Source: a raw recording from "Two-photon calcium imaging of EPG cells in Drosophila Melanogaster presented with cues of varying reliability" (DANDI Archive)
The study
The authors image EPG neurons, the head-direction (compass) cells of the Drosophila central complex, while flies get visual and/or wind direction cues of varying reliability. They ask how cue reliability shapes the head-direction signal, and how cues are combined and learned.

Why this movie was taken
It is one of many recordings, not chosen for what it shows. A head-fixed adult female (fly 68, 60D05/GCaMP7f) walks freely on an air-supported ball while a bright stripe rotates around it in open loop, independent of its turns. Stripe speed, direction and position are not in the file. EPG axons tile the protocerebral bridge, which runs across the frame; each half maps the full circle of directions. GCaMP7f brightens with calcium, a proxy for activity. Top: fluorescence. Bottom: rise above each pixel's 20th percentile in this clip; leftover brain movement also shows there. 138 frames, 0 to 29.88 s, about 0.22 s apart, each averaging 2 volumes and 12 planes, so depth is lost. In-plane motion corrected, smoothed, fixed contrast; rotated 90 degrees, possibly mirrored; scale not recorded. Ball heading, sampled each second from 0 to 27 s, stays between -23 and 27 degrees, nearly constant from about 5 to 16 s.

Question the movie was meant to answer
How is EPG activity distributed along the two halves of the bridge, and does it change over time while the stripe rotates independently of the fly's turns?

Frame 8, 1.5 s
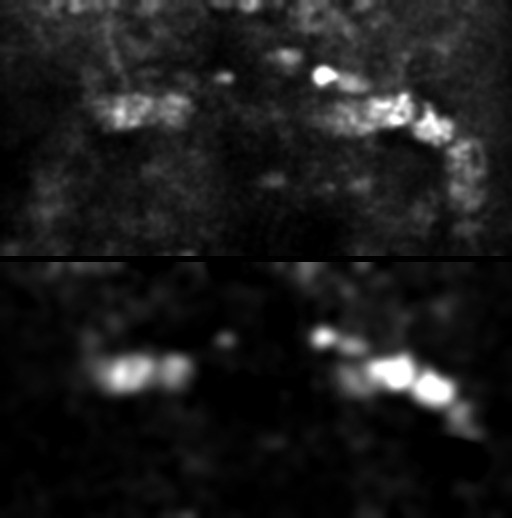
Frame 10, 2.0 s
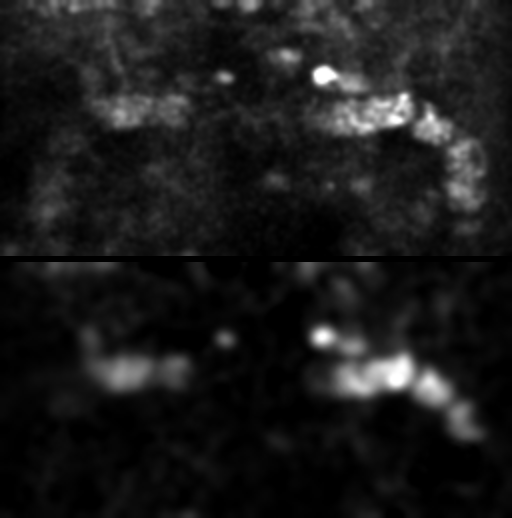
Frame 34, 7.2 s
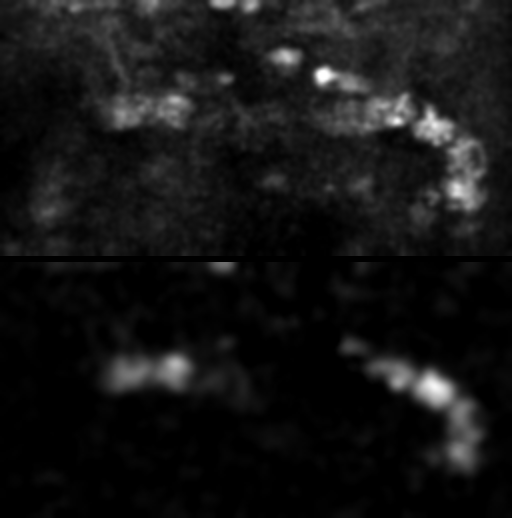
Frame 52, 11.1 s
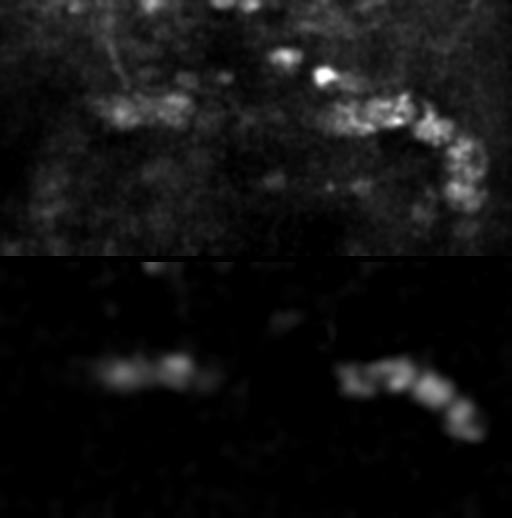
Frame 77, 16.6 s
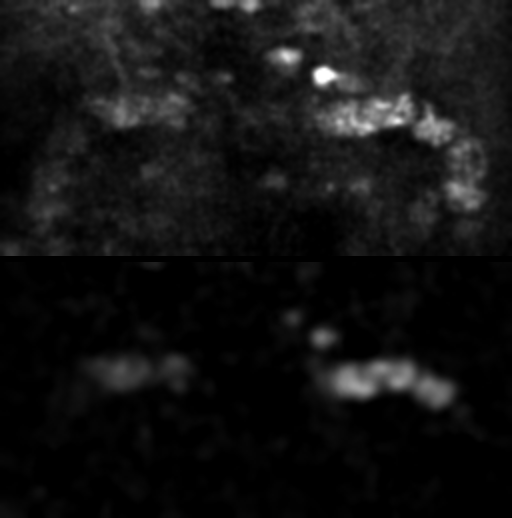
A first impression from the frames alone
Bump gain sinks and recovers about threefold while the travelling beat is intact. Seen: mid-bridge pulses fade from about 7 s, are weakest near 13-15 s and return abruptly at 17.0 s, with no missed beat. Background: ball heading is nearly constant from about 5 to 16 s. Established: EPG activity grows with turning. Inference: immobility or low arousal scales activity without stopping visual drive from moving it. Strength and timing of a compass bump would then be separately controlled, so a weak bump need not be a badly tracking bump, which matters for a study that reads certainty from bump amplitude.

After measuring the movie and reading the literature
Fly compass signal dims when the fly stops
In three of three flies that stopped turning for several seconds, the glow of the compass cells fell to about half or less and came back when turning resumed, and in the two flies whose signal was circling rhythmically it never missed a beat.

What cannot be tested comes first. There is no calcium-independent marker, no forward speed, no stripe position, and each fly gives one pause. Cause is therefore inferred.

The fly's compass is a bump of activity copied onto both halves of the protocerebral bridge. Here a stripe circles a fly that may turn or rest, and the bump sweeps round about every 1.9 s. The first reader saw the sweeping pulses dim and recover with no beat missed.

That is correct, with adjusted numbers. Pulse height falls from about 205 raw units to 98 and recovers to above 210, about twofold rather than threefold. The fade starts at 5-6 s, as turning stops. Every beat is present. The right lateral tip is an exception and does not dim below its starting level.

The dataset repeats it. Dimming occurs in 3 of 3 opened movies with a pause, from three flies, and in 0 of 2 without one. The rise above baseline drops from 221 to 116 in fly 68, 325 to 88 in fly 63 and 463 to 251 in fly 66, relative to the epoch after the pause. The beat continues in 2 of 2 paused movies that have one; fly 66 has no regular beat and cannot test this.

Several measurements count against a purely neural reading. Tissue outside the bridge dims too, by 12%, 6% and 3%, and its texture changes slightly (correlation 0.95-0.96, against 0.99 without a pause). If all of that were an optical loss, fly 68 would still lose 30%, fly 63 70% and fly 66 43%. Averaging 12 planes hides depth movement, so a focus shift may contribute, most of all in the main movie. The link with turning rests on single slow events: in flies 63 and 66 one of 26 shifted alignments does as well. Seconds with no recorded turn at 19-20 and 22-23 s kept full amplitude. Beat gain was also low early in the main movie and in the second fly 68 movie while the fly turned, so low beat gain alone does not mark a pause.

The best reading is that movement sets the size of the bump and vision moves what remains. The first half is published: EPG amplitude rises with rotational speed and depends on ExR2 dopamine neurons (PMC9729112), and varies with angular velocity (PMC5440168). The first reader's further claim, that strength and timing are separately controlled, is supported only as far as two flies keeping time through a 2- to 3.5-fold loss. What may be left as new is the fade over seconds, seen in two of three flies, with the third falling faster.

The passages found in the source paper do not describe this. They exclude immobile moments from encoding accuracy; whether amplitude averages do so was not found. A real, repeated, largely known effect.

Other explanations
1) Depth or focus shift when the fly stops: about 12% as main cause, likely a contributor in the main movie, where background normalisation cuts the loss from 48% to 30%. For: background texture still-vs-moving 0.95-0.96 in the three paused clips, 0.99 in the two others; slopes 0.81, 0.89, 0.93. Against: the loss remains about 70% in fly 63 and 43% in fly 66 after normalisation; both halves fade; beat phase is kept. A calcium-independent marker is needed and does not exist here.
2) Brain-wide drop with stopping: plausible part; background falls in all three. Walking-linked brain-wide rise is published.
3) Forward walking, not turning: not separable.
4) Stripe contrast change: about 2%; the beat is unchanged and the dips follow each fly's own pause. Stripe record unavailable.
5) Bleaching: excluded by recovery.
6) Indicator decay: single pulses fall within one 1.9 s beat, so an envelope of tau 2.3 s is not just indicator off-time (inference). Fly 66 falls with tau 0.7 s, which indicator decay could partly shape.

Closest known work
Nearest: PMC9729112 (opened). Same: EPG bump amplitude rises with rotational speed (Fig. 4d, stated as confirming earlier reports), nearly lost when ExR2 is hyperpolarized; Fig. 3 measures bump amplitude per cue rotation cycle, and per the Fig. 2a legend the fly is not on a treadmill there. Differs: ellipsoid body; no stop-and-restart time course in the passages read. What is left as new: only the seconds-long decay envelope with the beat kept, in two flies.
PMC5440168 (opened): amplitude but not half-width varies with angular velocity; suggests low amplitude destabilizes the compass.
PMC10168698 (opened): brain-wide activity tracks walking; PB-EB components activate at walk onset.
PMC6395010 (abstract only): global increase with walking.
PMC12724720 (opened): nothing on this point found.
PMC4704792 and PMC7753972 are not in the open collection.

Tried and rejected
Corrected since the first draft: the claim that fly 63 lost tracking at its weakest. Pulse timing in four places along the bridge shows every beat present, though pattern coherence fell to 0.85 and left-right prediction to 0.88. The claimed amplitude threshold for tracking is withdrawn. Fly 66 is no longer used as evidence of lost tracking, because its bump also failed to circle regularly while it moved.
Width: fraction of the right half above half-maximum moved in different directions (main 0.40 to 0.45; fly 63 0.44 to 0.33; fly 66 0.48 to 0.31), so no width claim.
Two-component SVD decoding failed even in strong epochs and was dropped. A 12-21 deg phase advance in pauses depends on fitted frequency and self-turns; not claimed. Bleaching, in-plane drift, saturation, repeated frames: excluded. Projection: the mean of 12 planes hides depth movement and cannot be undone. Motion correction and smoothing act alike on all frames. Excerpting: each clip is the first 276 volumes, whole file, so the pause was not selected.

